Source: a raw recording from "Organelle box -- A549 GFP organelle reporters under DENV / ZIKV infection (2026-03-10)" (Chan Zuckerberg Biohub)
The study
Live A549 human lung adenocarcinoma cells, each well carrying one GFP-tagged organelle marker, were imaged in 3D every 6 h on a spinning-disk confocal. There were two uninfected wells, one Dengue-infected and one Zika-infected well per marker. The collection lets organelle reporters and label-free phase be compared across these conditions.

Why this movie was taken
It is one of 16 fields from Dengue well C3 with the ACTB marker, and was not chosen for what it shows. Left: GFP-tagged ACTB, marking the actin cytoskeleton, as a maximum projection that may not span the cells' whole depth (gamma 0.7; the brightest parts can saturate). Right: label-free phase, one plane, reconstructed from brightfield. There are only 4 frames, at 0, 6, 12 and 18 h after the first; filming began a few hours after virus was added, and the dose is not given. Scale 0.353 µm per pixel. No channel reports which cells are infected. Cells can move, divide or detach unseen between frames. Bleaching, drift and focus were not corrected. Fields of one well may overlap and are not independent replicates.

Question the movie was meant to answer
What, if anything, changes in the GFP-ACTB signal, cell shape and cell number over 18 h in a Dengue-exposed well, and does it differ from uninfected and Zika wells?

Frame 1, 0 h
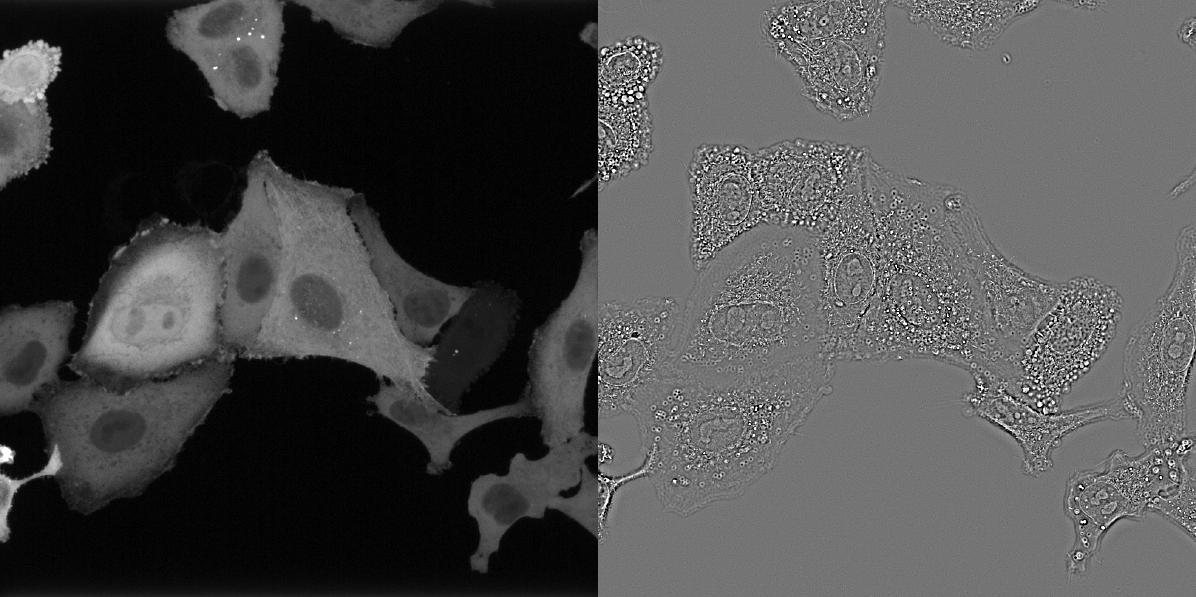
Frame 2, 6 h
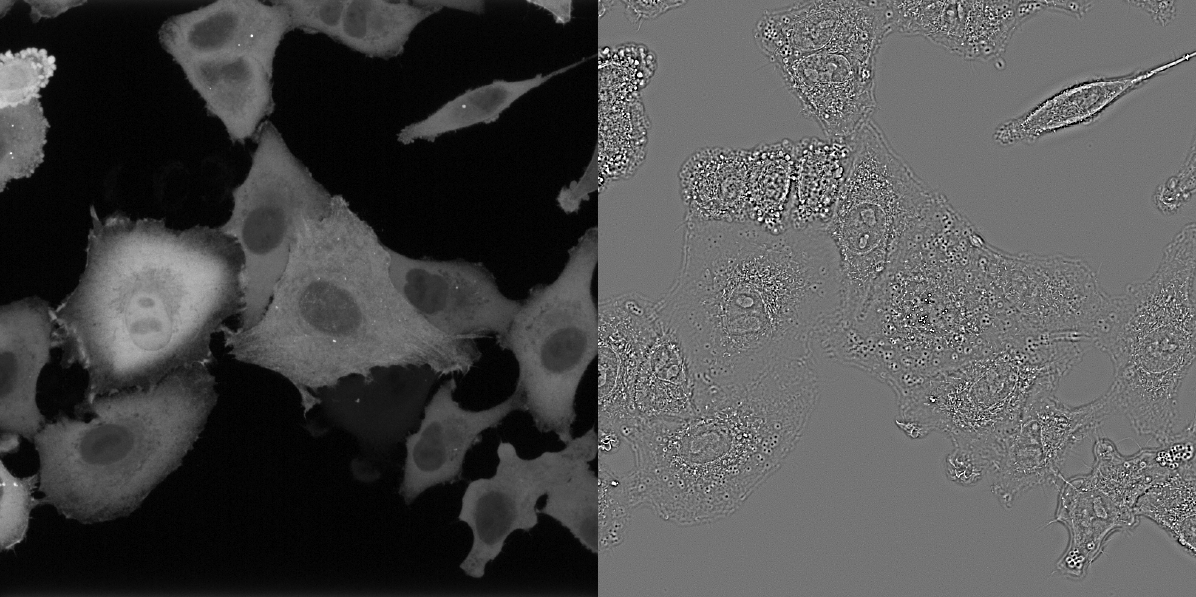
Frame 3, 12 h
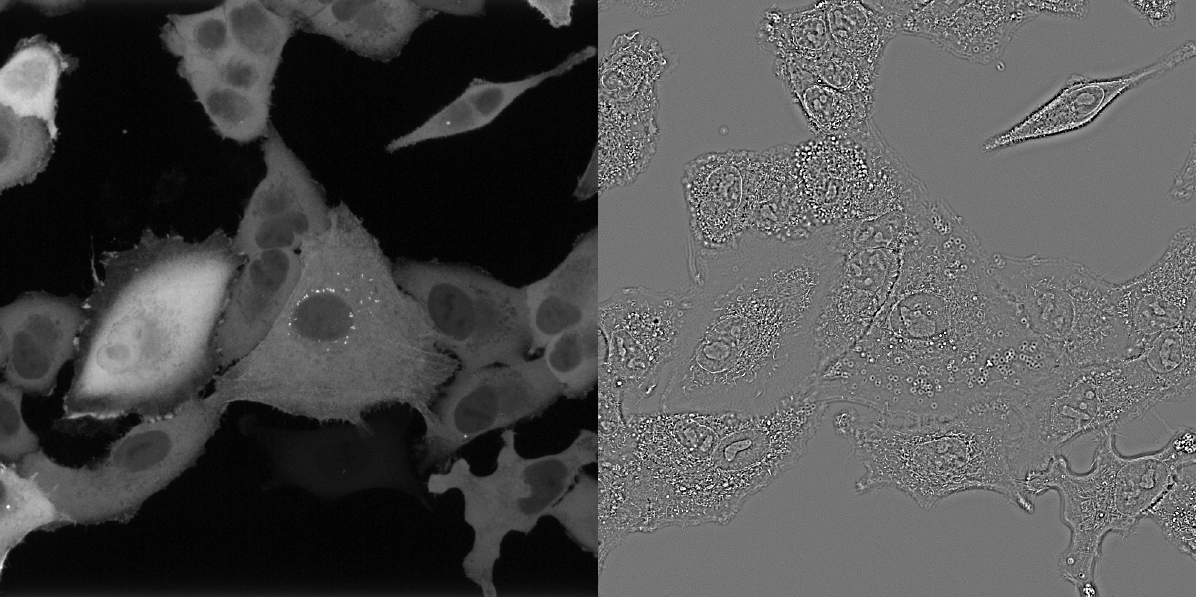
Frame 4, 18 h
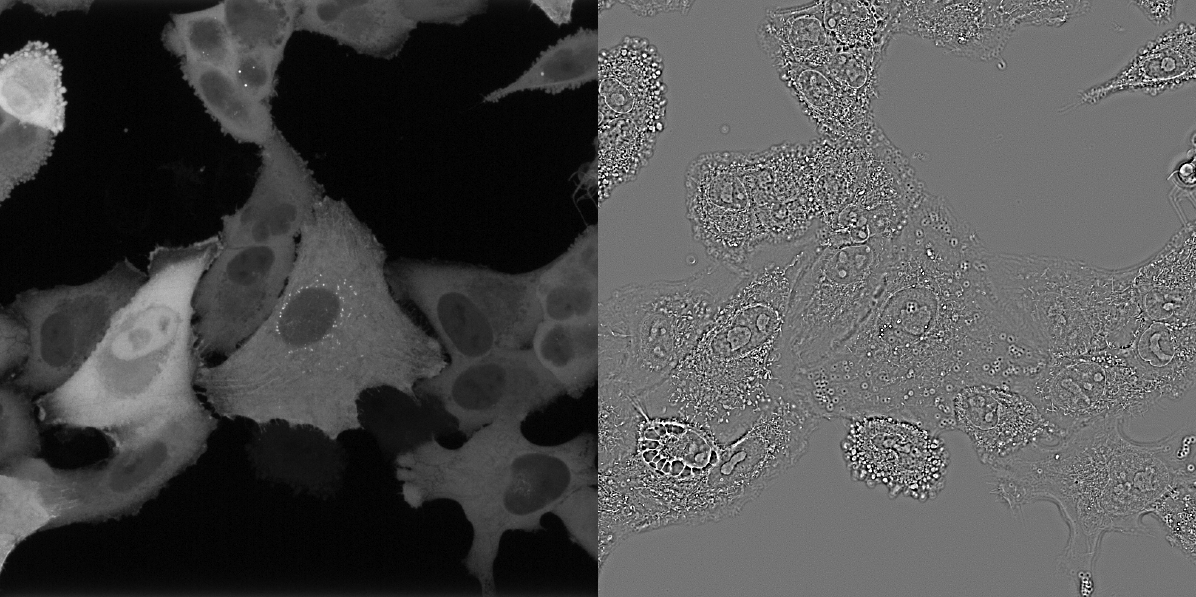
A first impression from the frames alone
A lasting ring of GFP-ACTB puncta assembles around one nucleus. Frames: by the notes' counts, puncta rise from about 6 at 0 and 6 h to about 26 at 12 h and 36 at 18 h. They hug the nuclear outline, while the cell's fine bundles, spread shape and adhesion persist. The ring spans two time points and neighbours lack it, so passing debris or noise is unlikely. Inference: actin-coated endosomes or lysosomes, autophagic bodies, ER-associated actin or reporter aggregates. Dengue replicates on perinuclear ER, so a link is worth testing, but one cell cannot support it.

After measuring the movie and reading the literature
Bright actin-reporter dots ring one cell's nucleus
In one large cell of a dengue-exposed well, bright dots of the actin reporter were seen all around the nucleus at 12 and 18 hours but not at 0 or 6 hours; what they are, and whether the virus matters, cannot be told from this recording.

What the dots are, and whether Dengue matters, could not be tested: there is no z-stack, organelle marker, filament stain or infection marker. What is seen is one event in one cell.

A large, well-spread cell in this Dengue-exposed field has 4 and 2 bright GFP-ACTB dots within about 4 µm of its nuclear edge at 0 and 6 h, then 20 and 33 at 12 and 18 h, occupying 11 of 12 sectors. The rise holds at three thresholds. Density is highest beside the nucleus, with a looser group on one side. The ring is in frames 3 and 4 only; 6 h spacing cannot show that any dot persisted. The cell stays spread and keeps its fine bundles.

Could the projection have made it? Dots elsewhere did not rise (24, 37, 28, 35), sharpness did not improve, and the nucleus-to-cytoplasm ratio stayed at 0.54-0.59, against a field-wide change. But the phase plane cuts this cell differently early and late, and only 0 and 2 dots lie over the nucleus in the late frames, so partial depth coverage is possible. Dark peaks also rose slightly (7, 7, 14, 10), and falling cell brightness raised relative contrast; neither matches the size of the rise, and summed dot signal tripled.

No ring was found in two other Dengue fields, one Zika field or two uninfected fields. At 18 h it is 1 of 104 detected nuclei, 0 of 33 in uninfected fields, with an imperfect detector. All eight broadest hits elsewhere were viewed and were texture, edges or scattered dots. One of 57 Dengue-field nuclei against 0 of 33 gives no evidence for a viral effect.

My best guess is perinuclear endolysosomal, autophagic or Golgi-derived vesicles, actin-decorated or loaded with reporter. Inert aggregates or autofluorescent storage bodies are the main rival. The phase image does not support a granule identity. Actin-dependent endosome transport and actin-propelled autophagic vesicles make vesicles plausible but are not this result. The INF2 rim is described as a rim, not dots. The nearest flavivirus paper opened reports bulk perinuclear F-actin relocation in Zika-infected Huh7 cells; what is left as new is a single unidentified example of discrete dots.

The record has no paper and does not mention it. Raw z-stacks and all 62 ACTB fields come first; phalloidin, LAMP1/LC3 and dsRNA stains would address identity and infection.

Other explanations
1. Inert reporter aggregates or lysosome-stored/autofluorescent material, not actin filaments (about 25%). For: compact bright dots occur in all wells, including uninfected. Against: many appear between two samples in one cell, and summed signal tripled while cell intensity fell. Autofluorescence was not tested.
2. Focus or depth coverage revealing pre-existing dots (about 15%). For: phase shows droplets over the nucleus at 0-6 h and the nuclear outline at 12-18 h; almost no dots lie over the nucleus, as a partial-depth projection could give. Against: stable nucleus/cytoplasm ratio, stress fibres visible before and after, no rise in puncta elsewhere and no gain in sharpness. Not excluded without the z-stack.
3. Nuclear-envelope or ER actin assembly, such as the INF2-dependent rim (about 5%). For: position at the nuclear edge, and stable rims exist in some cells. Against: separate dots and an outlying cloud, not a continuous rim.
4. Dengue-driven actin recruitment (about 4%). For: perinuclear F-actin relocation is reported in Zika infection. Against: absent from the 2 other Dengue fields and the Zika field; no viral marker.
5. Noise, compression or debris (about 1%): contrast, number and two time points argue against it.

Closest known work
Nearest opened: PMC10766649 (passages): Zika relocates F-actin to the perinuclear region via SUN2/NS1 in Huh7 cells. Same: flavivirus setting, perinuclear actin. Differs: fixed cells, infection confirmed, bulk relocation rather than dots. Left as new: only one live example of discrete reporter dots ringing a nucleus, unidentified.
PMC12868199 (passages): perinuclear actin rim, 1-5 min in some cells, stable in others. Differs: rim rather than dots, different triggers.
PMC9616786 (passages): perinuclear F-actin ring needing INF2; no puncta passage found.
PMC6314544 (passages): JMY/LC3 vesicles move on actin and gather perinuclearly under bafilomycin. Same: perinuclear vesicles linked to actin. Differs: overexpression, drug block, U2OS.
PMC3098849 (passages): actin needed for endosomes to move to the perinuclear region in HeLa; no GFP-actin ring in the passages.
PMC5927470 (passages): retromer/WASH/Arp2/3 actin patches on a bacterial vacuole; different pathogen and location.
PMC4930482, PMC3380866 (search openings only): perinuclear endosome cloud; WASH/actin endosomal domains.

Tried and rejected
- A first whole-field count at a loose threshold (0.25) mixed in actin texture and gave a cluster of 41 in the Zika field at 18 h, equal to this cell's; viewed, that is cortical/cell-edge texture. At 0.35 it fell to 22 against 33, and at 0.7 to 3 against 14.
- First nuclear-ring screen returned no output; the rerun worked and found the known ring in both frames. It misses some nuclei and adds false ones, so its counts are not true frequencies.
- Phase colocalisation gave no match.
- A folder other9 was counted in a check, but its identity could not be confirmed; it is excluded.

